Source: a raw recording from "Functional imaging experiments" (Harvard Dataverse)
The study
The authors use two-photon imaging of single mushroom body output neuron types (MBON03, MBON04 or MBON22) in 27 tethered flies, each recorded in five 5-minute trials: alone, before, during, and 1 h and 2 h after a second fly is let in.

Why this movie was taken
It is the first trial, the fly's own control: alone, 10 min after mounting. The adult female, group-housed (inferred from the label "gro"), is head-fixed on an air-supported ball. Neurites of MBON04 (MBON-beta'2mp-bilateral) express GCaMP6s and tdTomato. Three panels show one field: top, green, GCaMP6s (calcium); middle, GCaMP6s dF/F, black (0 or less) through purple and orange to pale yellow (1.5 or more), F0 being each pixel's 20th percentile, with dim pixels damped; bottom, magenta, tdTomato, a calcium-insensitive structural marker. Single plane, 0.311 µm/pixel, orientation unknown; 300 frames 1.00 s apart, each the mean of 8 raw frames. Rigidly aligned on tdTomato and smoothed; edges exposed by alignment are filled by reflection. Focal drift, deformation and bleaching are uncorrected, so changes shared with tdTomato may not be calcium. The authors excluded the first minute, when laser onset appeared to affect fluorescence. No timed stimulus; walking is not shown.

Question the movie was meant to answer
Does calcium in these neurites change while the fly is alone, and if so, when and where?

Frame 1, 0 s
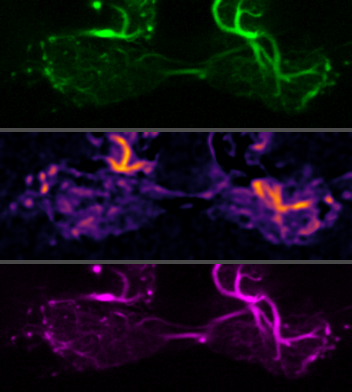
MBON04 is a mushroom body output neuron, and this plane cuts its neurites on both sides of the brain: thick primary branches, two fine meshworks edged by bouton-like swellings, and slender processes crossing between them. From other work, each MBON04 places only sparse dendrites in the β'2mp compartment, where cholinergic Kenyon cells carry sensory signals and PAM dopamine neurons can tune those synapses, and sends dense axons to both hemispheres [PMC4273437]. The bouton-edged meshworks may therefore be largely axon terminals; the plane alone cannot settle it. MBON04 is thought to be glutamatergic and, with related β'2 output neurons, to bias behaviour toward avoidance [PMC4273436]. Spikes and synaptic drive admit calcium, which brightens GCaMP6s over roughly a second, whereas tdTomato reports only how much neurite is in the plane. This solitary trial therefore measures spontaneous activity, perhaps linked to walking or arousal, before any social encounter.

GCaMP6s already stands above its low baseline in selected neurites: about 1 dF/F in a curved branch and its base on one side and in the descending branches on the other, with weaker elevation in both meshworks. The neighbouring thick trunk and main crossing process sit near baseline, so the rise is not uniform. That could be local calcium, but those branches may simply be better in focus now than later. With laser onset also possible in this excluded first minute, I would not call it activity yet.

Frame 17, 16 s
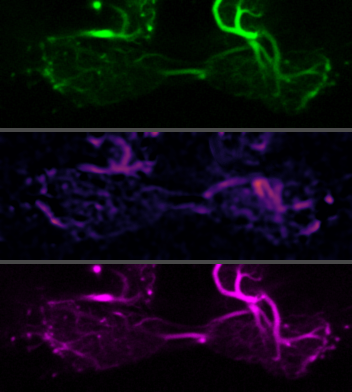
MBON04 carries a calcium rise on both sides as scanning begins, and then a tissue shift changes which neurites are sampled. GCaMP6s relative to tdTomato peaks at 1-3 s, about 10% above the first frame in both meshworks and 25-35% above it in the second side's descending and lateral branches. The branches lose most of this by about 7 s and the first meshwork by about 10 s, while the second meshwork fades more slowly, as expected when pumps and buffers clear calcium. The crossing process shares a smaller rise that takes some 15 s or more to fade. Synchrony across the midline suits a neuron whose axons reach both sides. This fly's four other trials open with the same fast rise and slower fall, so a response to laser onset is likelier than spontaneous activity.

The curved branch does not share this transient: it stays bright through 13 s and drops by 16 s in step with tdTomato, so focus explains it. Focus also keeps the descending branches bright through 13 s, after most of their calcium has gone. The oblique process along the first meshwork's edge becomes clearer by 16 s for the same reason.

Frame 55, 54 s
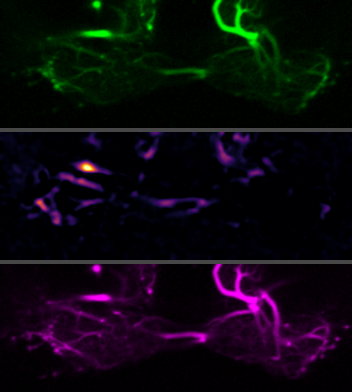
MBON04's calcium drifts downward through this stretch with two weak rises, mostly hidden by the brain moving through the imaging plane and back. GCaMP6s relative to tdTomato falls from 16 to 54 s by about 15-20% in both meshworks and by more than 25% in the second side's lateral branch, consistent with recovery from the response at scan onset. The exceptions come at 28-34 s and 44-48 s, when the descending and lateral branches regain some 30% and the meshworks roughly 5-15%. These small shared rises could be brief synaptic drive.

The large brightness switches have another cause. The curved branch brightens most at 29 s, when its tdTomato also peaks; by 41 s the spindle-shaped trunk, oblique processes and main crossing process are raised instead; the first set returns at 48 s and the second by 54 s, with tdTomato reshaping to match. Such reversible switching probably reflects body movement or muscle pull on the brain.

Beside the second meshwork, the outer descending branch and upper crossing process have less GCaMP6s at 54 s than at 16 s although tdTomato stays bright there, so their calcium has probably eased toward rest.

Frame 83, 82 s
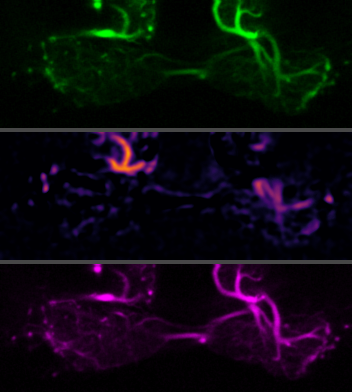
MBON04's calcium reaches a low and then rises twice, weakly and on both sides, while the brain moves between recurring depths. GCaMP6s relative to tdTomato is lowest at 56-59 s. Within about 2 s, by 61 s, it climbs about 20% in both meshworks and more than 30% in the second side's lateral branch; it has eased by 65-68 s. A second rise peaks at 74 s, and calcium stays partly raised through 82 s. Because both sides move together, a shared drive or a signal carried by bilateral axons is more likely than local events, though each rise is small.

The bright branches mostly follow depth. The spindle-shaped trunk, oblique processes and main crossing process stand out at 54-59 s and again at 73 s. By 77 s the curved branch replaces them and holds through 82 s, with its tdTomato sharpening as before. The outer descending branch belongs partly to both stories: depth changes how much of it is sampled, but its GCaMP6s also gains on its tdTomato after 59 s. Steps between repeatable positions suggest changes in posture or muscle tone, though the fly's behaviour is not shown.

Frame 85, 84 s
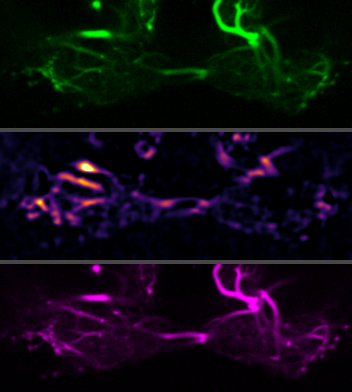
MBON04 was almost certainly carried to a different depth by brain movement within about 2 s, rather than activated. The curved branch and opposite descending branches lose their raised GCaMP6s by 83 s, while the spindle-shaped trunk, oblique processes and outer boutons rise modestly, then strongly by 84 s; the trunk reaches about 1.5 dF/F. tdTomato makes the same exchange: the curved branch nearly vanishes as the oblique processes and bouton-bearing twigs sharpen. Newly sampled neurite therefore explains this large rise. A brief muscle contraction or postural change could supply such a fast shift.

Underneath, calcium changes little. The second meshwork's diffuse elevation at 83 s becomes patchy by 84 s, but GCaMP6s relative to tdTomato slips only about 5% there and holds steady in the first meshwork. In the second side's descending and lateral branches it stays modestly raised throughout, with only a slight fall in the upper descending branch. The weak elevation of the previous seconds has therefore not yet ended.

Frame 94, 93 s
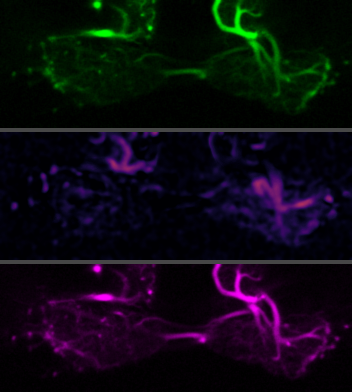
MBON04's weak calcium elevation clears from both sides and then rises again, across two brain depths. From 84 to 86 s GCaMP6s falls in the spindle-shaped trunk and oblique processes, but their tdTomato falls with it, so partial movement explains that step. The meshworks behave differently: their GCaMP6s drops relative to tdTomato and reaches baseline by 88-91 s, and the descending and lateral branches follow down to a low at about 90 s, as expected if weak drive ends and pumps clear calcium. The oblique processes leave focus and the curved branch returns by 90 s.

From 90 to 93 s GCaMP6s climbs again. Relative to tdTomato it gains about 20% in the second meshwork, about 10% in the first and about 30% in the lateral branch. tdTomato sharpens by only about 10% in the descending branches, so drift contributes but cannot produce the whole rise. Shared Kenyon cell or dopamine drive could start such an episode, and so could input onto MBON04's axons.

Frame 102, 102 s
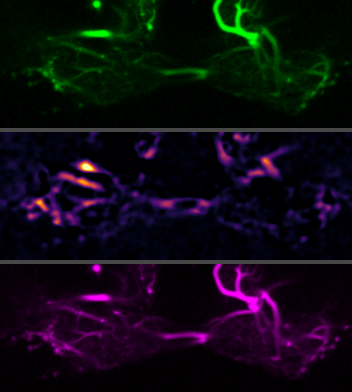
MBON04's calcium rise peaks on both sides at 97-98 s and then clears quickly, while brain movement produces the largest brightness changes. GCaMP6s relative to tdTomato reaches about 20% above its low level in both meshworks at 97 s and about 50% in the second side's descending and lateral branches at 97-98 s. By 99 s the meshworks have lost about half of it, and the branches follow. The meshwork haze looks patchier at 97-98 s only because the brain has shifted to the curved-branch depth, where that branch sharpens in tdTomato. An episode of several seconds that fades over 1-2 s suits brief shared drive followed by calcium clearance.

By 101-102 s the brain has moved to the opposite depth. The spindle-shaped trunk, oblique processes, outer boutons and main crossing process rise, and tdTomato shows the oblique processes and bouton-bearing twigs sharpening while the curved branch fades. Newly sampled neurite best explains this switch, probably through another postural or muscular pull. The descending and lateral branches look dim there, yet still hold some 25% extra GCaMP6s per tdTomato, so their calcium has not fully cleared.

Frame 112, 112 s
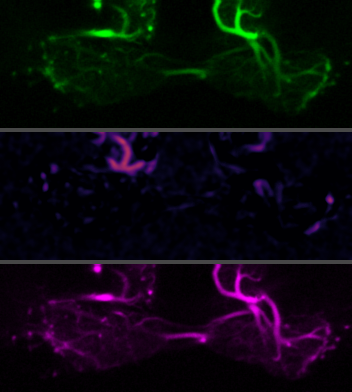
MBON04 finishes clearing calcium early in this interval and then stays quiet, while the brain holds one depth, slips partly away, returns, and jumps to the opposite depth. In the second side's descending and lateral branches GCaMP6s relative to tdTomato falls from about 25% above its low level at 102-104 s to near that level by 106 s, and the faint haze of both meshworks disappears at about the same time. It then remains low through 112 s, although the brain passes through both depths, so quiet does not depend on one focal position. Shared drive had probably ended and pumps removed the remaining calcium.

The spindle-shaped trunk, oblique processes and main crossing process are high through 104 s, dip at 105 s, partly recover by 107 s and regain most of their brightness by 109-110 s. tdTomato follows the same course, the trunk losing about a quarter at 105 s and recovering, so a partial postural shift explains the dip. By 112 s the curved branch and its base replace them as the oblique processes fade.

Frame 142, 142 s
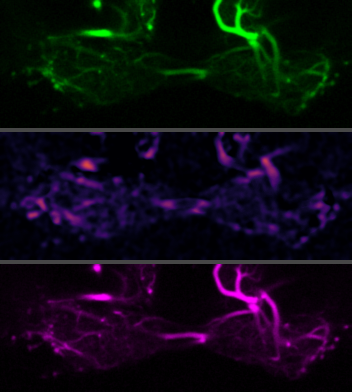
MBON04 now gives clear spontaneous calcium activity shared by both sides. From 113 to 117 s GCaMP6s rises through both meshworks and the second side's branches, and peaks at 118-120 s, nearly 30% above the low level in the first meshwork, about 25% in the second and about 50% in the lateral branch relative to tdTomato. The curved branch also brightens strongly at 119-120 s, but its tdTomato does the same, so that part is focus. Calcium has halved by 122 s and is gone from the meshworks by 127 s.

A second episode starts at about 129 s. Both meshworks and the branches are raised by 132-133 s, ease at 134-135 s, rise again by 137 s and remain raised, with another dip near 140 s, at 142 s. This succession crosses different depths: at 127 and 142 s the spindle-shaped trunk is similarly bright, yet only at 142 s are the meshworks raised. The upper descending branch takes part too, so its brightening is not only a fine process coming into focus.

Shared Kenyon cell or dopamine drive, perhaps tied to walking or arousal, could produce these bilateral rises; in other work mushroom body dopamine neurons follow bouts of walking [PMC10168698].

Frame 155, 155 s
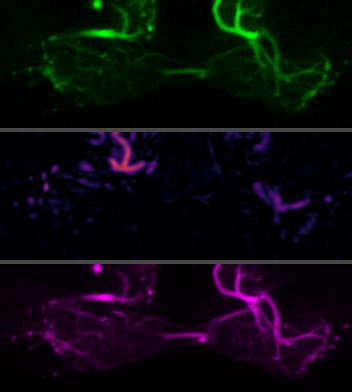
MBON04's spontaneous calcium rise probably lasts until about 146 s and then clears from both sides, which strengthens the case that it was real activity. Both meshworks are still diffusely raised at 146 s, after a weaker, patchier moment at 144 s when the brain shifted to the curved-branch depth. By 149 s they are close to baseline and stay there, a fall within about 3 s that fits pumps and buffers removing calcium once shared input ends.

Two roughly matched depths support this. At 153 s the spindle-shaped trunk and crossing process are about as bright as at 142 s or brighter, yet the meshworks are dark. At 155 s the curved and descending branches return in tdTomato, but GCaMP6s there and in the meshworks is lower than at 144 s. The large branch switches still mostly reflect brain movement. Withdrawal of Kenyon cell or dopamine drive could end such an episode; whether 144 s was a real dip remains unclear.

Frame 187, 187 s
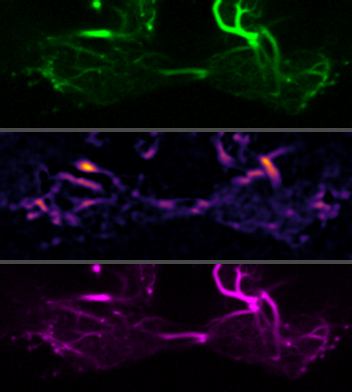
MBON04 enters a longer active stretch that first spans both sides and then becomes stronger on the second. From 155 to 160 s GCaMP6s relative to tdTomato climbs about 20% in the first meshwork and 10-15% in the second, and about 40% in the second side's descending and lateral branches, while the curved branch and tdTomato stay close to their 155 s appearance. Calcium then fluctuates rather than ending: both meshworks are still raised at 166 s and ease by 169-172 s. At 176 s they look nearly dark in dF/F, yet they keep part of the extra GCaMP6s per tdTomato and the branches keep more.

At 178-181 s the second meshwork climbs to about 35% above its low level while the first falls to 10-15%, and it is still about 30% up at 184-187 s across opposite depths. Because one side rises as the other falls, focus is an unlikely cause; the two arbors can evidently be driven, or can retain calcium, unequally. Shared Kenyon cell or dopamine drive with unequal local strength, or input onto the axons of one side, could explain it.

The bright trunk, oblique processes and boutons at 187 s mostly reflect a further depth shift, as the curved and descending branches fade in tdTomato.

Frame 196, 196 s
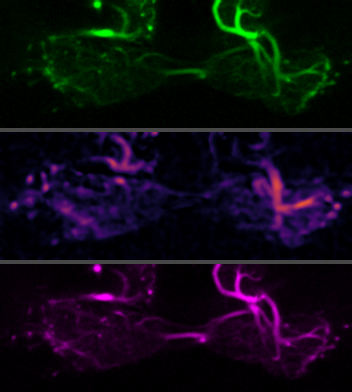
MBON04 probably begins another spontaneous calcium rise on both sides, after a depth shift and a partial lull. The spindle-shaped trunk and oblique processes lose their brightness by 190 s as the curved branch returns in both reporters, so movement explains that exchange. The second meshwork's diffuse signal also weakens by 191 s, in part through calcium: relative to tdTomato it has lost about a third of its rise, and the two sides are closer to equal.

From 191 s, with the curved branch already in focus, GCaMP6s spreads through the first meshwork by 193 s and climbs in both meshworks through 196 s, reaching 35-40% above the low level. Between 195 and 196 s the meshworks keep brightening while the curved branch does not, and tdTomato changes little, which favours calcium over drift. Shared Kenyon cell or dopamine drive could build over these few seconds. The descending branches and the lateral process joining them rise most on the second side; they sharpen by about 10-15% in tdTomato after 191 s, so part of that is focus, but GCaMP6s gains well beyond it.

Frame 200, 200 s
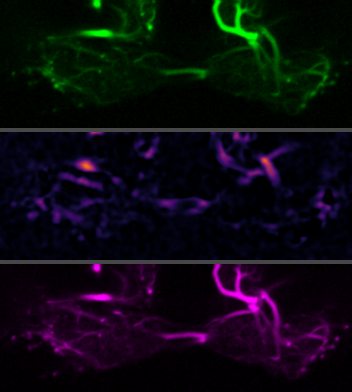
MBON04's spontaneous calcium rise peaks near 196 s and then clears from both sides over several seconds. From 196 to 198 s GCaMP6s falls through both meshworks while the curved branch brightens at 197 s and is still at least as bright at 198 s as at 196 s. tdTomato changes little, so loss of focus is an unlikely sole cause. Relative to tdTomato, the meshworks have lost about half of their rise by 199 s and about two thirds by 200 s; the lateral process falls to half over the same 4 s. That pace is plausible for GCaMP6s once shared Kenyon cell or dopamine drive ends and pumps remove calcium.

Brain movement then takes over the picture. The curved and lower descending branches dim at 199 s and are largely replaced by 200 s by the spindle-shaped trunk, oblique processes, main crossing process and upper descending branch. tdTomato shows the same exchange, including the fine process beside that branch, so these late rises reflect newly sampled neurite. In the upper descending branch calcium is in fact still falling as its brightness climbs. Both meshworks look largely dark, with no sign of renewed activity.

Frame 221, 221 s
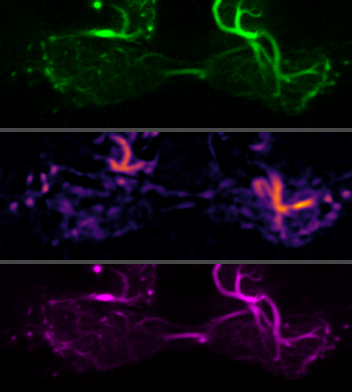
MBON04 goes quiet and then starts a strong spontaneous calcium rise in two abrupt steps, larger on the second side. From 200 s the meshworks and branches keep losing GCaMP6s relative to tdTomato until about 207 s, then stay low through 214 s as the brain drifts from the spindle-trunk depth to the curved-branch depth, so the low signal is not tied to one focal position.

Between 214 and 215 s, within a single second, GCaMP6s per tdTomato jumps by some 10-15% in both meshworks and about 30% in the lateral branch. The brain shifts at the same moment, but tdTomato in the descending and lateral branches falls slightly, so more neurite in focus cannot cause the jump. The level holds through 220 s, then steps up again at 221 s, when the descending and lateral processes reach about 1 dF/F. The curved branch is about as bright at 221 s as at 214 s, yet both meshworks are raised, which again favours calcium. Shared Kenyon cell or dopamine drive switching on within a second, or input onto the axons, could explain such steps.

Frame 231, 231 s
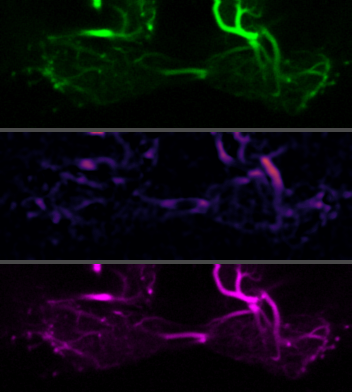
MBON04 stays active on the second side while the first fluctuates, and then calcium falls quickly on both. From 221 to 226 s GCaMP6s relative to tdTomato drops by about a tenth in the first meshwork and more in the lateral branch, but the second meshwork holds its elevation; the dimming of its haze is mostly focus, since the curved branch's tdTomato declines too. By 227-229 s the first meshwork has recovered and the branches rise again, so drive was renewed within a continuing episode rather than starting from rest.

From 229 s to 231-232 s GCaMP6s collapses in both meshworks, with at least half of their rise gone in about 3 s, and falls in the descending, lateral and crossing processes as well. tdTomato changes by only a few per cent in the meshworks and up to about a tenth in the branches, so this is clear calcium clearance. The upper descending branch looks brighter than the lower at 231 s only because slightly more of it is in focus; relative to tdTomato the two fall together. Shared Kenyon cell or dopamine drive probably paused, letting pumps clear calcium, although both sides keep some residual signal.

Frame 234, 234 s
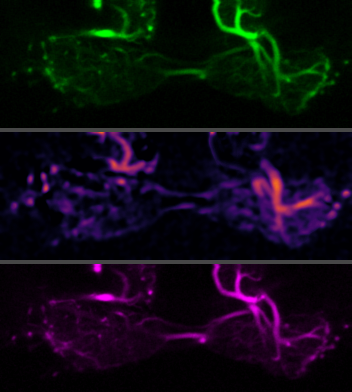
MBON04 probably starts another spontaneous calcium rise on both sides, again strongest on the second, after a lull of only a second or two. Calcium is still low at 232 s: both meshworks are dark, and the upper descending branch has dimmed further, extending the clearance seen at 231 s.

By 233 s the brain has moved to the curved-branch depth, as the curved branch's sharper tdTomato shows, so the first step of the rise is mixed with newly sampled neurite. From 233 to 234 s, however, tdTomato changes little while GCaMP6s climbs in both meshworks and in the descending and lateral processes, which reach about 1 dF/F. The curved branch brightens only slightly. At 214 s a similar depth came with dark meshworks, so focus alone is an unlikely explanation.

Renewed Kenyon cell or dopamine drive could recruit both arbors within a second. Outer boutons brighten too, but several have just come into focus, so calcium entry at those presumed output sites is not established.

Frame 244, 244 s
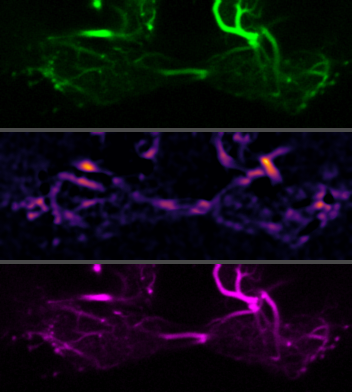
MBON04's spontaneous calcium rise eases over several seconds rather than ending abruptly, and brain movement then takes over the signal. The best comparison is 234 s with 239 s: the curved branch is about equally bright and tdTomato looks similar, yet the second meshwork and the second side's inner descending branch are dimmer, while the first meshwork has hardly changed. The 237 s frame lies between them at a different depth, with the curved branch dim but both meshworks still diffusely raised, so that haze does not depend on one focal position. Waning Kenyon cell or dopamine drive could explain this slow decline, compared with the roughly 2 s clearance near 230 s.

By 242-244 s the first meshwork has lost about half of its rise relative to tdTomato, but the second keeps roughly two thirds, and the descending and lateral branches also stay well raised, so input probably continues there. The spindle-shaped trunk, oblique processes, main crossing process and upper descending branch brighten by 244 s as tdTomato sharpens the oblique processes and loses the curved branch. That late rise is mainly newly sampled neurite, and it makes the remaining meshwork haze look like patches.

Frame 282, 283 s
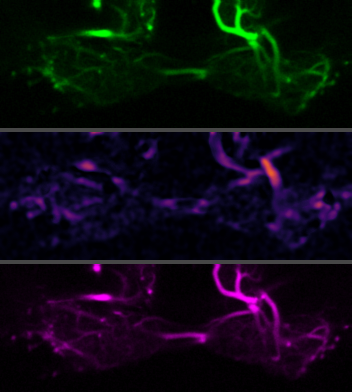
MBON04 remains active for most of this stretch, with a rise at 248-250 s and a stronger pair on both sides at 272-280 s. At 248-250 s GCaMP6s spreads through both meshworks, about 30-35% above the low level relative to tdTomato, and most strongly in the second side's descending and lateral processes. It eases from 251 s: by 257 s the first meshwork has lost more than half, the second somewhat less, and the low comes at 262-264 s, when even then the branches keep part of their calcium.

The next rises begin with the second side's branches at 266-267 s. From 270 to 273-274 s both meshworks fill with diffuse GCaMP6s again, dip at 276 s and refill at 277-280 s, reaching 33-40%, among the highest levels since scan onset. By 283 s they are already declining. Shared Kenyon cell or dopamine drive arriving in repeated bouts could produce this.

Brain movement sets the branch pattern. The trunk, oblique processes and main crossing process peak at 261-262 s, the most extreme depth so far on that side, and return at 276 s, with the curved branch between. The 276 s dip coincides with such a shift, so its depth is uncertain.

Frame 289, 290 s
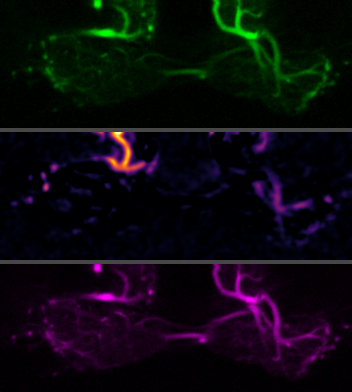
MBON04's bilateral calcium rise dies away steadily from 283 s, reaching a low by 289-290 s, while the brain moves between its two familiar depths. Relative to tdTomato, both meshworks lose about half of their remaining elevation by 287-288 s and more by 290 s, and the descending and lateral branches fall alongside them. The haze is reduced mostly to patches by 285 s as the spindle-shaped trunk, oblique processes and main crossing process climb. Those neurites hold nearly steady through 288 s in both reporters, as expected for a fixed depth, so the falling meshwork signal against them is calcium clearing slowly, probably because drive wanes rather than stops at once.

The switch back takes about 2 s. At 289 s the trunk and curved branch are both only weakly raised; by 290 s the curved branch exceeds 1 dF/F and its tdTomato returns as the oblique processes fade. The meshworks are nearly dark at both moments. An intermediate position therefore does not by itself produce the haze, which supports calcium as its cause at 283 s, although 289 s may average two depths. Kenyon cell or dopamine drive was probably low here.

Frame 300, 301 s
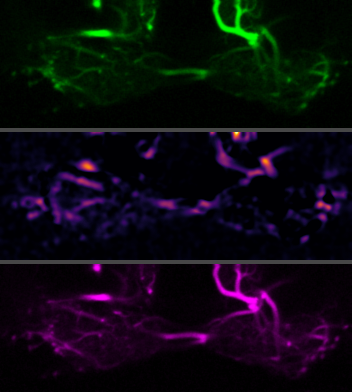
MBON04 ends this solitary trial with a small calcium rise on both sides and then a clearer one mainly in the first meshwork, while brain movement drives the larger brightness changes. The brain swings between its two usual depths every few seconds: the curved branch gives way to the spindle-shaped trunk by 292 s, partly returns at 294 s, then yields again at 296-297 s. tdTomato makes the same exchange, including the oblique processes and the fine process beside the upper descending branch.

GCaMP6s relative to tdTomato rises a few per cent in both meshworks at 293-294 s and eases by 296 s. At 298 s it jumps by about 15% in the first meshwork within a second but only about 5% in the second, and then decays partly by 301 s. The onset coincides with a depth change, but the haze outlasts it: the trunk is no brighter at 301 s than at 296 s, when the haze was almost absent. Stronger local drive or axonal input on one side could explain this.

Across the trial, MBON04 shows repeated calcium episodes, usually bilateral and seconds long, within a longer raised stretch from 215 to about 283 s; whether they accompany walking cannot be tested here.

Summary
MBON04 places sparse dendrites in the β'2mp compartment, where Kenyon cells drive it and dopamine tunes those synapses, and sends dense axons to both hemispheres [PMC4273437]; it is thought to bias behaviour toward avoidance through glutamate release. Here both meshworks and the second side's descending and lateral branches show repeated calcium episodes lasting seconds. The first, at 1-3 s, recurs at the start of all five of this fly's trials, so laser onset probably causes it. After small rises at 28-34, 44-48, 61, 74 and 97 s, clearer ones peak near 118-120, 133-146, 160, 196 and 221 s. A raised stretch from 215 to about 283 s includes a sharp dip at 231-232 s and further peaks near 234-238, 249, 273 and 278-280 s; a final rise at 298 s is mainly on the first side. The quietest spells are 56-59, 106-112, 127 and 205-213 s. Shared Kenyon cell or dopamine drive is plausible, as is input onto the axons, but neither was measured.

Many of the largest dF/F changes come from brain movement between recurring depths. The curved branch dominates at one and the spindle-shaped trunk, oblique processes and main crossing process at the other, with tdTomato changing to match.

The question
Yes: calcium very probably changes while the fly is alone. Relative to tdTomato, GCaMP6s ranges over about 50% in the meshworks and up to about twofold in the descending and lateral branches, while the curved branch and trunk vary by only 3-4% although movement changes their tdTomato far more. Tissue position explains only about a fifth of the faster meshwork changes. The clearest events are the jump from 214 to 215 s, the fall from 229 to 232 s, and the rises at 113-119 and 191-196 s. The curved branch and trunk show no calcium change that I can detect; the main crossing process shows a small, slow one. Calcium also climbs slowly from about 60 s onward. This fly's other trials show a similar climb from an early low, so recovery from laser onset or unequal bleaching may contribute. One fly, without walking data, cannot show what triggers these events.

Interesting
First, the two meshworks rise and fall together closely (correlation about 0.9, and still 0.87 after removing what tissue position predicts). Each MBON04 sends axons to both sides, so one cell's activity could give this without common input. Yet the second side is stronger at 178-190 s and the first at 298 s. In the connectome, MBON01 makes over 200 synapses onto MBON04's axon [PMC7909955], which offers one route to local differences. I am confident of the synchrony and moderately of the asymmetry. Volumetric imaging while silencing MBON01, Kenyon cells or dopamine neurons would test it.

Second, decline varies: about 3 s at 229-232 s and 196-199 s, but about 7 s or more after 280 s. Input may stop or wane, rather than clearance itself changing. Faster imaging with voltage recording or brief optogenetic activation could separate these.

Third, calcium tends to be higher when the brain lies toward the curved-branch depth (correlation about 0.55; unrelated signals would rarely exceed 0.2), though any such link is weaker in the fly's other trials. A posture or walking state may move the brain and accompany MBON04 activity, as mushroom body dopamine neurons follow walking in other work [PMC10168698], but some residual focus effect remains possible. Synchronized leg, proboscis and ball tracking would test this.

